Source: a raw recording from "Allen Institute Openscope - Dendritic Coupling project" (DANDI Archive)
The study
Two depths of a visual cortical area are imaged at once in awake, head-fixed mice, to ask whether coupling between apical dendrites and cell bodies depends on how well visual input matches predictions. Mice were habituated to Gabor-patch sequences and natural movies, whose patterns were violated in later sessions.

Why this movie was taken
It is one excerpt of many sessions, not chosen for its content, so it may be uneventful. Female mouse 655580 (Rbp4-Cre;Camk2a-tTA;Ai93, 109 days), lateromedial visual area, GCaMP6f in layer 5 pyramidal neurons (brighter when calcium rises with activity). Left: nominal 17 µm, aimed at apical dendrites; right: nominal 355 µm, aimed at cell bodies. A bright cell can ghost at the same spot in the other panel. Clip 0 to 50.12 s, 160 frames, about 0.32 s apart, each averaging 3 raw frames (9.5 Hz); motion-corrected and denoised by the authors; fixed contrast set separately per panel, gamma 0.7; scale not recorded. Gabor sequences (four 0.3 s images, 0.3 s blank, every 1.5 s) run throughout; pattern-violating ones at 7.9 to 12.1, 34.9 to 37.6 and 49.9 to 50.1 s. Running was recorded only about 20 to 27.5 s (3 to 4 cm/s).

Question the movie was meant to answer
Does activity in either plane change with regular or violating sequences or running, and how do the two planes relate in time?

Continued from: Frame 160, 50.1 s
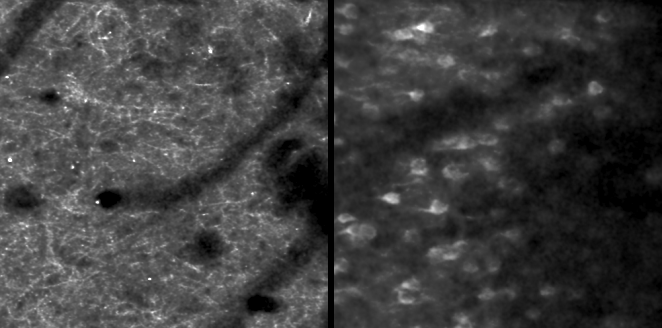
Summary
Layer 5 pyramidal neurons receive feedforward and local input near their somata and, in other work, much feedback on their apical tufts; back-propagating spikes and dendritic calcium spikes can couple the two. GCaMP6f reports sparse, asynchronous activity at rest: individual somata brighten within one or two frames and fade in about a second, as expected for short spike bursts. Somatic transients appear about once a second across the plane, in regular and violating sequences alike. A first tuft event peaks at 2.5 s, close to somatic transients at 2.8 s.

The busiest period overlaps running. From about 20.2 s both planes brighten overall, and somatic transients rise to 3.6 to 6 per second. Tuft branches fire in turn at 20.5, 22.1 to 22.4, 23.6 to 24.0, 24.6, 24.9 to 25.2 and 25.5 s, alongside changing somata. Transients thin out after about 26 s, and the general glow ends at 28.4 to 29.0 s, shortly after recorded running. At rest, strong events return in somata at 44.4 and 45.1 s and in a different set of tuft branches at 46.0 s.

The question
The movie answers this only partly. Neither violating block raises the rate of somatic transients above its resting level. In a related design the fourth image carries the violation [PMC10860604]; if so here, the cells active at 8.5 and 11.3 s fire too early in the sequence, and only one soma, from 37.5 s, has suitable timing. It also fires at 42.2 s without a violation. The third block starts too late to judge. Running coincides with clearly more activity in both planes: individual cells take turns, one soma stays raised throughout, and the overall lift is sustained. This agrees with other layer 5 recordings, where locomotion raises activity without changing soma to tuft coupling [PMC6974354], but there is only one bout here, and a small focus shift with movement may contribute. The planes sometimes brighten together (20.5, 24.6, 24.9, 37.8 s) and sometimes one without a clear partner (45.1, 46.0 s). Without traced trunks, and at 0.32 s sampling, neither coupling nor order can be established.

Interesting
1. One soma beside the vessel shadow fires six times (5.4, 8.5, 11.3, 20.5, 34.0, 38.5 s), always 0.45 to 0.65 s into a 1.5 s sequence, in regular and violating blocks and at rest or running. It may respond unreliably to a middle image. The agreement is unlikely by chance for one cell (about 4 in 10,000), less striking once chosen from about 30; aligning the whole session to image onsets would test it.

2. The long tuft branch, upright segment and part of the curved branch light at both 20.5 and 24.0 s, whereas the 46.0 s event uses different dendrites. Many events light several separate branches together, which fits tuft-wide events: in other layer 5 neurons almost all tuft transients are global and accompanied by somatic ones, while about 40 per cent of somatic transients fail to reach the tuft [PMC6974354]. Tuft events without a visible soma here therefore probably have parents outside the imaged plane. Tracing branches in a structural z-stack would test this.

3. Dendritic calcium often falls sooner than somatic calcium: the long branch drops by 20.8 s and the fork by 24.9 s, while candidate somata remain bright. Slower somatic kinetics, reported elsewhere [PMC6974354], could explain this, or somata may keep spiking. Confidence is low because the pairs are untraced; fast imaging of one sparsely labelled neuron would distinguish these.

